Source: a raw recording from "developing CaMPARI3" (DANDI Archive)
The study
CaMPARI is a fluorescent calcium sensor that violet light converts permanently from green to red while calcium is high. Its fluorescence also dims reversibly on binding calcium, the opposite sign to GCaMP. To develop CaMPARI3, the authors expressed CaMPARI1 and candidate variants in mice with viral vectors and compared them by two-photon imaging of the living visual cortex.

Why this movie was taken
It is one of many recordings comparing variants. Here CaMPARI1 variant 12 was delivered by retro-orbital injection of a PHP.N-capsid virus and imaged at 950 nm, 130 µm deep by the recording's name, during visual stimulation (type and timing not stored). Left: fluorescence, fixed contrast. Right: same area, fall below each pixel's 85th percentile in units of estimated noise; white means dimming, as expected if calcium rises. Clip 0 to 59.6 s, 150 frames of 0.4 s, each averaging 12 raw frames, then smoothed in time and space. It is a 172x172 px crop of a 512x512 field, enlarged 2-fold; crop and excerpt were chosen using the authors' traces, not at random. Motion and bleaching are uncorrected; faint flickering mottle is noise, and movement, bleaching, stray light or vessel shadows can also show. Scale not recorded.

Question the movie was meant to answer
Does the sensor's fluorescence change over time during visual stimulation, and if so where and when?

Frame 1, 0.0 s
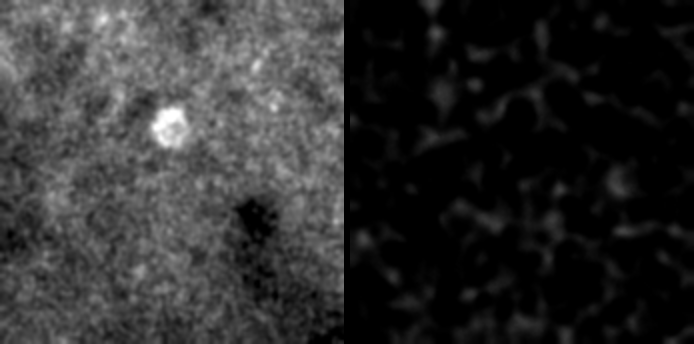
Neurons in the upper layers of mouse visual cortex are being watched in the living brain for calcium entering as they fire. One cell body shines well above its surroundings, with a bright rim and slightly dimmer centre, as expected if CaMPARI1 variant 12 fills the cytoplasm and is largely kept out of the nucleus. The mottled glow around it is probably neuropil, the mesh of fine dendrites and axons carrying sensor from many cells. The dark patch beyond the cell is probably a blood vessel or its shadow, since blood carries no sensor.

When a visual neuron spikes, voltage-gated channels admit calcium. In CaMPARI, calcium-loaded calmodulin then grips its partner peptide, distorting the attached fluorophore and dimming it; fluorescence should recover as pumps and exchangers clear the calcium. Without violet light, no permanent conversion is expected, so the experiment tests this reversible dimming, with brightness falling as activity rises.

At this moment the cell is near its bright state, consistent with low calcium. The dimming map is dark at its position, and the faint patches elsewhere look like noise. One frame cannot show whether it is silent, nor whether it responds to the stimulus.

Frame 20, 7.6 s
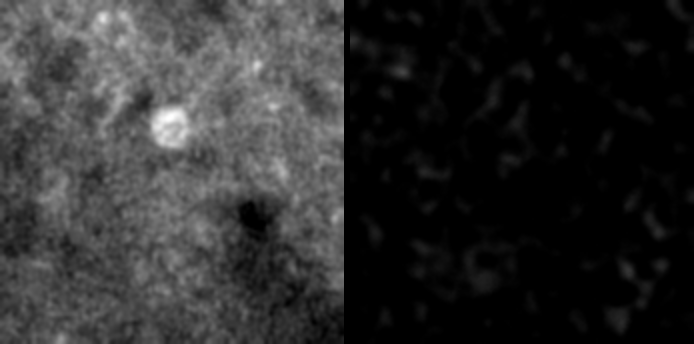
The neuron shows no clear calcium response over these 7.6 s. Its cell body stays bright, still with a brighter rim and dimmer centre, so most of its sensor is probably calcium-free. Around 2.4 s a faint dimming patch overlaps one side of the cell body and is absent by 4.0 s. It is no stronger than the flicker elsewhere, so it does not count as a response; a weak calcium rise, a slight shift of the cell and noise would look alike here.

The neuropil shows only scattered patches that do not recur in the same places, giving no sign of a shared calcium rise in its dendrites and axons. The dark, probably vascular patch holds its position, arguing against large tissue movement.

This steadiness does not prove silence: isolated spikes may admit too little calcium to dim the sensor detectably. Nor does it show that the neuron ignored the stimulus, whose timing is unknown.

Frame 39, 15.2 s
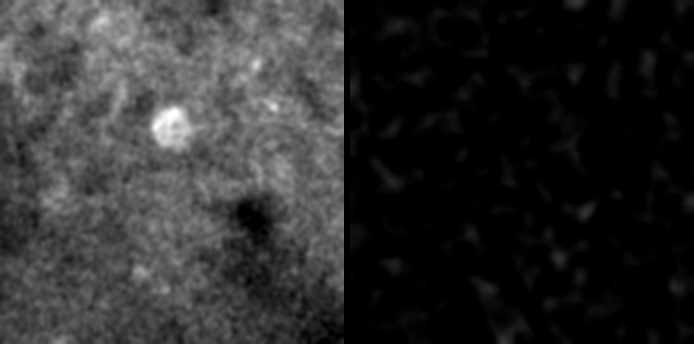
The neuron still shows no resolvable calcium response, now through 15.2 s. Its cell body stays bright and the dimming map stays largely dark there, so its sensor is probably still mostly calcium-free, with entry through voltage-gated channels either low or cleared too quickly to detect. No progressive fading is evident either, so bleaching is not yet a visible concern.

The surrounding neuropil gives only scattered, non-recurring patches, with no coordinated dimming that would suggest many dendrites and axons being driven together.

A faint ring farther out in the tissue, clearest at 14.0 s, may be a second, weakly labelled cell body with sensor in its cytoplasm and little in its nucleus. At 15.2 s a faint loop of dimming lies close to it. A small calcium rise could produce this, but so could noise or a slight focus change; at this strength it is not an event unless it persists or recurs.

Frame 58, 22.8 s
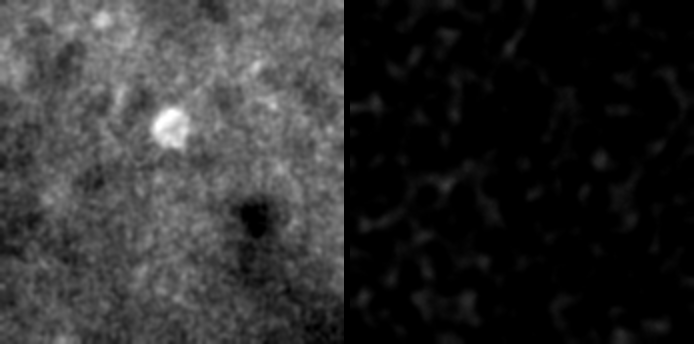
The neuron still gives no resolvable calcium response, now through 22.8 s. Its cell body remains bright with no dimming above the background flicker, so most of its sensor is probably still calcium-free. The dim centre is distinct at 16.4 and 21.6 s but partly filled in at 20.4 and 22.8 s. Sensor would not enter and leave the nucleus that fast, so noise or slight focus shifts are likelier.

In the neuropil, a loose group of dimming patches near the probable vessel at 16.4 s has gone by 17.6 s. A small patch to one side of the neuron at 20.4 s is absent at 21.6 s. A brief calcium rise in a dendrite or axon is possible, but neither stands out from noise. The dimming loop at 15.2 s has not persisted either, so it remains unsupported as a cellular response.

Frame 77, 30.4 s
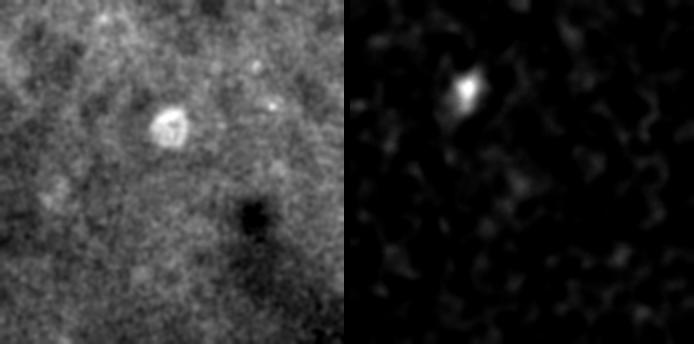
The first strong dimming of the movie comes from a small, weakly labelled structure in the neuropil beside the bright neuron, probably because calcium has risen there. A short bright streak, possibly a dendrite or the edge of a dim cell body, has largely sunk into the background by 30.4 s. The map shows nothing distinct there at 28.0 s, a faint patch at 29.2 s and a compact one far above the flicker at 30.4 s. This build-up over about 1 to 2 s would fit calcium entering during a burst of spikes or strong synaptic input and converting more sensor to its dim, calcium-bound state.

The bright neuron stays bright and in place, as does the probable vessel, so bleaching or a large shift is unlikely. A slight focus change could still hide a thin process; recovery in place or recurrence would favour calcium. The neuron itself still shows no clear response, and without stimulus timing the event cannot be called visually evoked.

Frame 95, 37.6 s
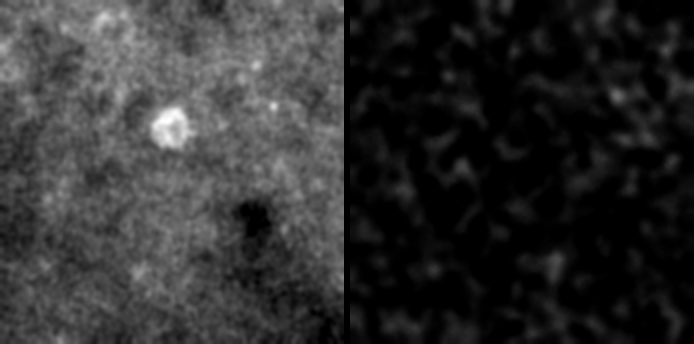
The small structure beside the bright neuron recovers, probably as pumps and exchangers clear calcium and its sensor returns to the bright, calcium-free state. Dimming does not ease at once: it stays near its maximum, about 13 to 15% below the resting level, until about 32.4 s, as if calcium entry continued. It then shrinks to a crescent at 32.8 s that is still well above the flicker, is about half gone by 33.0 s and is nearly lost in the flicker by 34.0 s. The faint streak is visible again in place at 35.2 s. This reversal rules out bleaching as the main cause and strengthens the calcium reading, although a local focus shift is not excluded.

Once it starts, the recovery takes only about 1.6 s, much like the onset, so the length of the event lies mostly in the plateau. Smoothing blurs both edges. The crescent, within a patch nearly as large as the bright cell body, hints at the cytoplasmic rim of a dim neuron.

The bright neuron does not share the event. Its soma dips by about 4% near 33 s, mostly at its centre, and regains part of that by 35 s, which is little more than its earlier wander.

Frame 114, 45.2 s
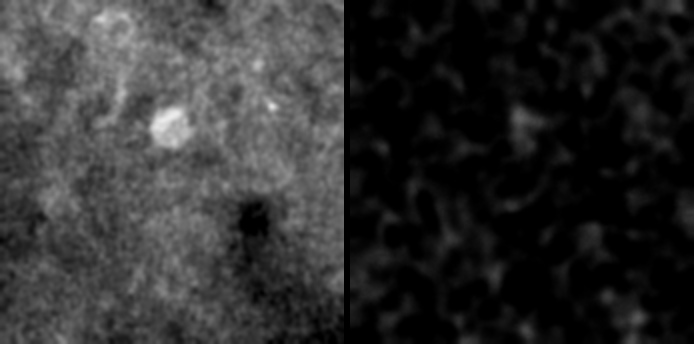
The bright neuron may be starting its first calcium rise, but the evidence is weak. Its brightness has sagged by a few percent since about 38 s, partly with the whole field, and by 45.2 s its cell body looks greyer and its rim less distinct. The map shows a patch covering much of it, slightly stronger than most of the flicker; a fainter patch lies there at 44.0 s, and one overlapping its edge at 41.6 s has mostly faded by 42.8 s. If real, a modest calcium load is probably shifting part of its sensor into the dim state, well short of the neighbouring structure's earlier event.

A slight focus change is a serious alternative. At 45.2 s a faint ring, probably a weakly labelled cell body, stands out more clearly. So does the curved streak beside the bright neuron, which belongs to the structure that dimmed near 30 s; it is back at about its resting brightness, so it shows no second event. A new focal plane could sharpen these while dimming the bright neuron. Continued dimming followed by recovery would favour calcium.

The neuropil shows no coordinated dimming.

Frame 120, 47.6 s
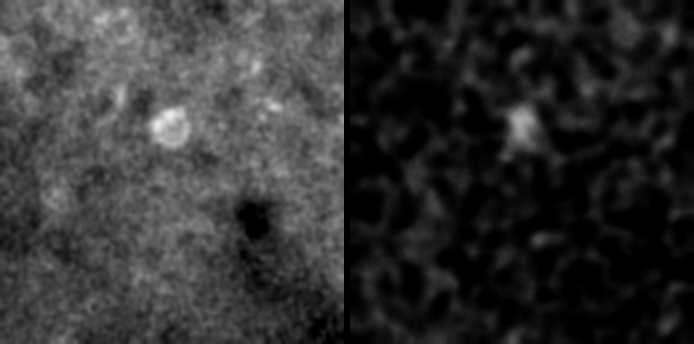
The bright neuron's cell body is now dimming clearly above the flicker, consistent with its first resolvable calcium rise, though a focus change remains a strong rival. The weak patch from 45.2 s persists without growing through 46.4 s, then strengthens steadily from 46.8 to 47.6 s, when the soma is about 6% dimmer than at 44 s. If this is calcium, a small early load was probably followed by further entry as firing increased, shifting more sensor into its dim state. The cell is still far brighter than its surroundings, so the loss is only partial.

The loss is larger in the centre than in the rim, so the rim stands out around a darker nucleus. A plane cutting more squarely through the nucleus would look like this. The rim dims too, however, as calcium in the cytoplasm requires, so the pattern does not decide between the two. A bright spot in the neuropil blurs and the curved streak of the structure that dimmed near 30 s looks shorter by 47.6 s. These hint at tissue movement, although the streak is an active neighbour and an uncertain marker of focus. Both causes may contribute; recovery is not yet visible.

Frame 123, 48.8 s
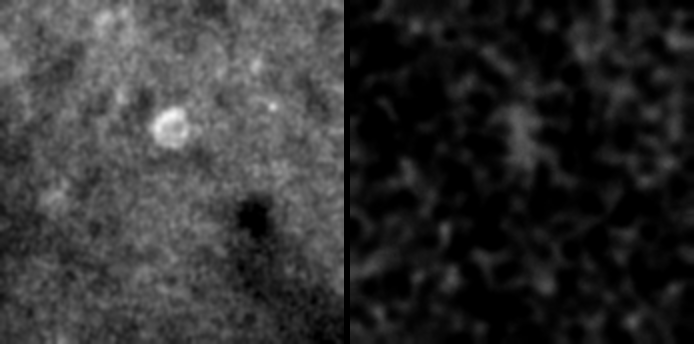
The bright neuron is recovering, probably because firing has eased and pumps and exchangers are clearing calcium, returning sensor to its bright state. Its dimming holds near peak through 48.0 s, drops by 48.4 s and is a weaker, diffuse patch at 48.8 s, with roughly half the lost brightness regained. This reversal argues against bleaching and fits a brief, modest calcium rise.

The structure that dimmed near 30 s behaves differently. Its curved streak keeps its resting brightness until about 47.2 s, then fades by about 5% by 48.4 s and stays faint as the bright neuron recovers. A very small calcium rise there is possible, but the change is far weaker than its earlier event, and a slight focus change would also do it. The two changes do not track each other, which makes one common depth shift a less complete explanation, without excluding movement. The bright neuron's dark centre and rim also stay distinct as the dimming fades.

A faint curved extension of the dimming beyond the cell body at 48.0 to 48.4 s could be a proximal dendrite carrying calcium, but it barely exceeds the flicker. The surrounding neuropil shows no coordinated response.

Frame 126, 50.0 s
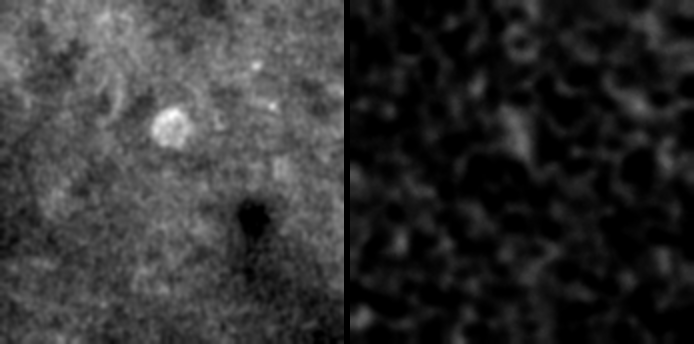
The bright neuron's recovery has slowed rather than finished. Its brightness stays on a shelf from 48.8 to 50.0 s, a few percent below its level at 44 s, and a weak dimming patch remains on the cell body, narrowing to a slanting strip across it. If this is calcium, the remaining sensor is probably returning to its bright state as calcium clears, perhaps held back by slow release or a little continued firing. The patch is barely stronger than the flicker, but it keeps its place from frame to frame.

Focus remains a rival explanation. The neuron's dark centre begins to fill in between 48.8 and 50.0 s, while the curved streak beside it, part of the structure that dimmed near 30 s, looks longer from 49.6 s. Both would fit a return toward the earlier focal plane. The streak, however, is still slightly dimmer than at rest, and as an active neighbour it could change for its own reasons. Tissue movement and a modest calcium rise may both have contributed to the dimming.

The neuropil shows no coordinated dimming; a weak patch near one bright spot shifts position and could be noise or slight movement.

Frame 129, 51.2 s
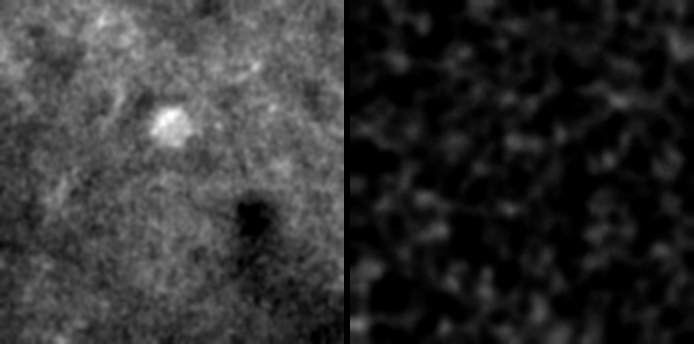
The bright neuron has essentially finished recovering to its level before the event, with most of its sensor probably back in the bright, calcium-free state. The strip of dimming on its cell body shrinks to a small spot by 50.4 s, and what remains at the cell's lower edge at 50.8 to 51.2 s is no stronger than the flicker. From the peak near 48.0 s, the return took about 3 s with a pause partway. That is slower than the neighbouring structure's earlier recovery, which took about 1.6 s once it began. Firing that tapered off could stretch it, as could a gradual return of the tissue to its earlier depth.

Focus change remains a strong rival. As the cell body brightens and its centre fills in further, a streak appears next to a bright spot in the neuropil and the probable vessel's outline alters. The curved streak of the structure that dimmed near 30 s shortens even as its brightness returns to about the resting level. Together these suggest the tissue is still moving slightly through the focal plane, so this event is less secure as calcium than the neighbour's. The neuropil shows no coordinated dimming.

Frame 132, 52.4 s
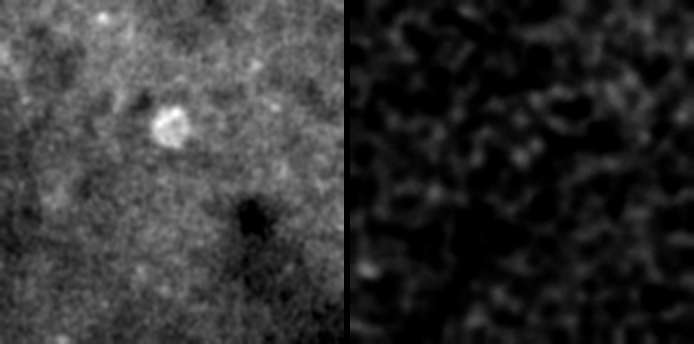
The bright neuron stays recovered, and most of its sensor is probably still calcium-free. Through 52.4 s its cell body remains bright, and the few weak dimming spots at its lower edge are no stronger than the flicker, so there is no sign of a second calcium rise.

The tissue probably shifts slightly in depth again. By 52.0 s the streak beside a neuropil spot has faded, the processes farther out blur and another spot sharpens. The neuron's dark centre and rim also return, yet without the broad dimming seen near 48 s. A clearer nucleus therefore need not come with such a loss of brightness, which modestly favours calcium for part of that event, although a different or larger shift could still explain it.

In the neuropil, a weak strip of dimming near that streak spreads and breaks up between 51.6 and 52.4 s. This fits noise or movement better than calcium in one dendrite or axon.

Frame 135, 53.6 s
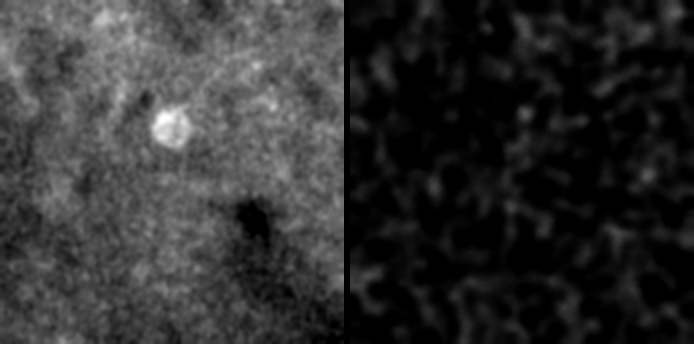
The bright neuron stays at its recovered level, with most of its sensor probably calcium-free, and shows no second calcium rise through 53.6 s. The weak dimming at its lower edge fades, and a small spot appears near its upper edge from 53.2 s. This covers only a fraction of the cell body and is no stronger than the flicker, whereas a calcium rise from spiking should dim most of the cytoplasm.

By 53.6 s a faint, thin process is visible between the neuron and a neuropil spot, probably a dendrite or axon drifting back into focus. The cell body does not dim as it appears, so small depth shifts evidently can change the visibility of fine processes without much effect on the neuron's brightness. This still leaves a larger shift possible for the event near 48 s.

In the neuropil, the weak streaks and spots of dimming change shape and fade without any coordinated response.

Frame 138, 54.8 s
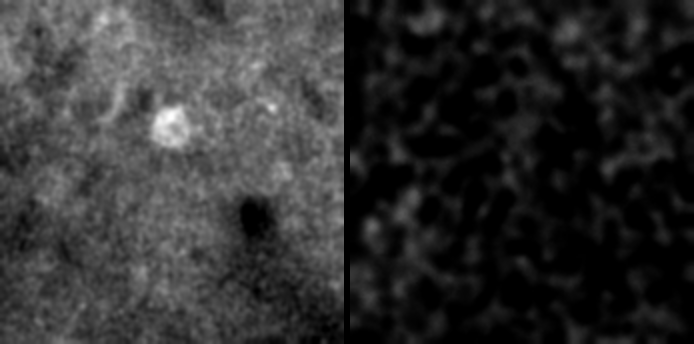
The bright neuron shows no clear second calcium rise through 54.8 s. Its cell body stays bright, with only a weak haze of dimming no stronger than the flicker, so most of its sensor is probably still calcium-free.

The thin process noted at 53.6 s is clearest at 54.0 s, when it seems to run from the neuron's upper edge toward a neuropil spot. It may therefore be one of this cell's dendrites, though a fibre passing close by would look the same. It fades by 54.8 s. Calcium could dim it, but the map shows no matching line, while another neuropil spot sharpens and the probable vessel becomes rounder. Another small depth shift fits better. The curved streak on the neuron's other side, part of the structure that dimmed near 30 s, also stands out, at about its resting brightness, so calcium there is probably low.

In the neuropil away from the vessel, a few dimming patches strengthen slightly from 54.4 to 54.8 s. A weak local calcium rise is possible, but with the tissue shifting they are not yet a response.

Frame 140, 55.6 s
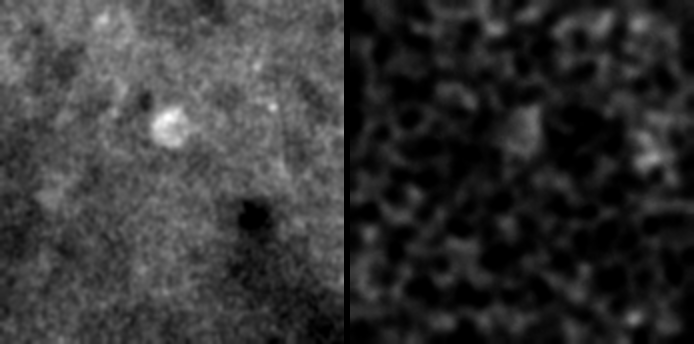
The small structure that dimmed near 30 s may be starting a second calcium rise. Its curved streak, at its resting brightness until 55.2 s, begins to fade at 55.6 s, and a faint arc of dimming appears in the same place. So far the fall is only a few percent, much of it shared with the tissue around it, so it needs to grow before it counts.

The bright neuron dims too. Weak dimming on its cell body at 55.2 s grows by 55.6 s into a patch over much of the soma, strongest along the side facing away from the streak and ending sharply at the cell's edge. Calcium entering with spikes should dim the cytoplasm more evenly, whereas a slight shift of the cell would darken one margin first. The cell remains bright, so any calcium-bound fraction is probably small.

In the neuropil, the patch noted at 54.8 s strengthens through 55.6 s and becomes the strongest here, about 7% darker than the general loss. Local calcium in dendrites or axons is possible, but a thin process appears beside it, and weak dimming rises across much of the field. Some tissue movement is therefore likely as well.

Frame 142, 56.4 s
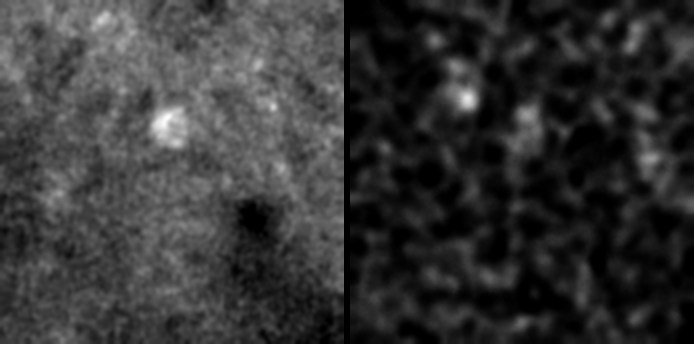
The small, weakly labelled structure beside the bright neuron is dimming again, at the same place that responded near 30 s, so calcium has probably risen there a second time. A faint arc at 55.6 s becomes a compact patch by 56.0 s and the strongest signal in the field by 56.4 s, as the short streak there sinks into the background. This build-up resembles the first event, though a little slower, and would fit calcium entering with a new burst of spikes or synaptic input. Recurrence favours calcium, but the tissue is shifting more now than it was then, so recovery in place is still needed.

The bright neuron's weak dimming fills more of its soma at 56.0 s, then by 56.4 s looks like a spot at its upper edge with a fainter haze below. The soma as a whole stays about 4% dimmer than at 54 s, part of it shared with the field. A small calcium rise is possible, but slight movement suits it equally.

The neuropil patch on the neuron's other side peaks at 56.0 s, rivalling the structure, and begins to ease by 56.4 s as the structure deepens, so the field is not changing in unison. It could be local calcium in fine processes or a fibre shifting in depth.

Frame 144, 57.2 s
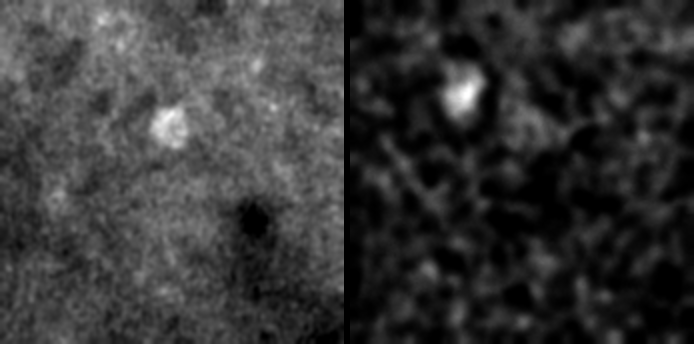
The weakly labelled structure is deepening its second response, probably as continued calcium entry outpaces clearance and shifts more of its sensor into the dim state. At 56.4 s its dimming is one strong spot with a fainter one beside it; these merge by 56.8 s into a patch at least as large as the bright neuron's soma, which strengthens further by 57.2 s, when the core is about 10% below its level just before the event. This extent supports a dim cell body rather than the single thin process I first considered. The patch is filled rather than ring-shaped, perhaps because cytoplasm above and below the nucleus contributes and smoothing blends the rim.

The bright neuron's weak dimming meanwhile loses its spot and spreads into a faint haze past the cell's edge. Its soma neither dims further nor recovers, staying about 3% low relative to the field, so a small, sustained calcium rise and a shift in depth both remain possible. The neuropil patch on its far side has largely faded by 57.2 s, so the strong dimming is local, which favours calcium over a field-wide shift. Recovery is not yet visible.

A thin diagonal line of dimming at 57.2 s could be a process, but it barely exceeds the flicker.

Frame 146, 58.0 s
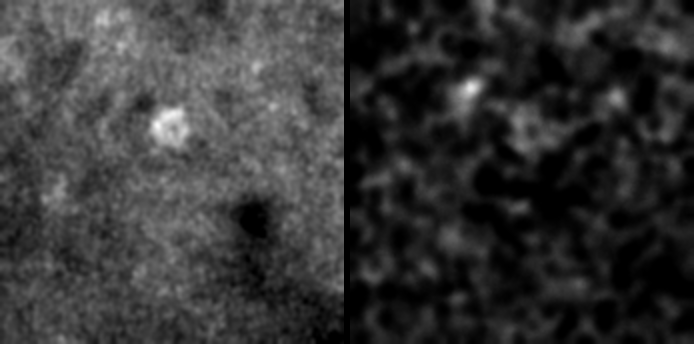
The weakly labelled structure is just beginning to recover from its second response, probably because calcium entry has eased and clearance is returning some of its sensor to the bright state. Its dimming is broad at 57.2 s and narrows by 57.6 s, and by 58.0 s it is a small spot at one end with a faint tail. The patch contracts quickly at its margins, but the core has regained only about a fifth of its lost brightness. The turn in place, following a similar earlier event, makes repeated calcium rises the best explanation. The lingering end could hold more calcium or simply more sensor in focus.

The bright neuron's weak haze persists and by 58.0 s roughly forms a ring. A cytoplasmic calcium rise sparing the nucleus could look like this, but the ring sits slightly to one side of the soma, and the cell's dark centre sharpens at the same time, so a small tissue shift fits at least as well. A bright spot in the neuropil beyond the neuron fades over the same frames, leaving a compact dimming spot beside it, which also suits a slight change of depth.

The diagonal line from 57.2 s remains at 57.6 s but largely breaks up by 58.0 s, so it is not established as an active process.

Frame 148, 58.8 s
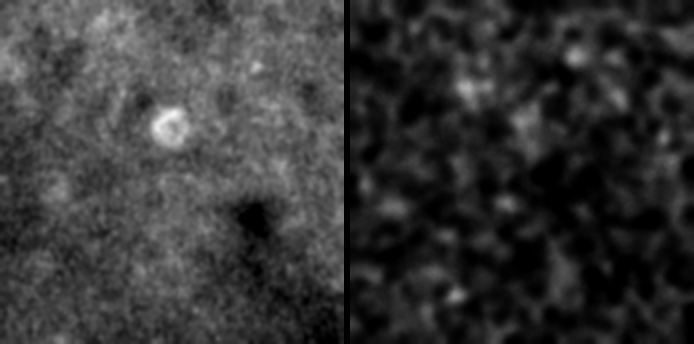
The weakly labelled structure is about halfway through its second recovery, probably because clearance is returning its sensor to the calcium-free state. The remaining bright spot of dimming weakens at 58.4 s, and by 58.8 s it is a double patch whose peak is little stronger than spots elsewhere, while a faint streak is again discernible beside it. The core is still about 6% below its level before the event, against about 10% at the 57.2 s peak. Recovery is therefore slower than in the first event, where most of it took about 1.6 s. Two build-ups in one place, about 27 s apart, the first reversed and the second reversing, make repeated calcium rises in one dim neuron the best reading, though the unknown stimulus timing leaves open whether they were visually driven.

The bright neuron's ring of dimming breaks up into a weak strip along one side of the soma, so the ring was probably not a cytoplasmic calcium pattern. The soma as a whole has not recovered, while its nucleus and rim become sharper, which fits another slight depth shift.

The dimming spot beside the faded neuropil spot persists through 58.8 s and others appear, but they are small and no coordinated response is seen.

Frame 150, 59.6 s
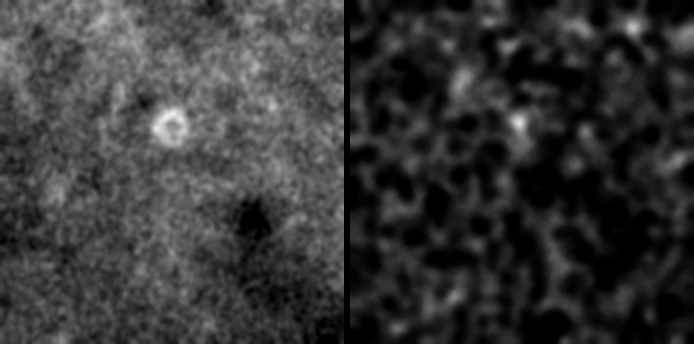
The weakly labelled neuron ends the clip close to baseline, most of its sensor probably calcium-free again. Its recovery continues from 58.8 s: by 59.6 s the core is within about 1% of its resting brightness relative to the surrounding tissue, and the streak is visible again. The double patch of dimming becomes a single faint, elongated one slightly farther from the bright neuron, where brightness is still a few percent low. That residue is too weak to separate slow final clearance from noise or movement.

The bright neuron's dimming contracts from a strip into a compact spot by 59.6 s, the strongest point in the field, though only slightly above the next spot in a grainier last frame. It lies over the darkening centre, which has fallen far more than the rim. Calcium in the cytoplasm should dim the rim, so a focal plane cutting more squarely through the nucleus is likelier.

Overall, fluorescence does change: one dim neuron probably had two calcium rises, strongest from about 30 to 32 s and near 57 s, while the bright neuron's dimming near 48 s and its sag from 55 s remain ambiguous. Without stimulus timing, none can be called visually evoked.

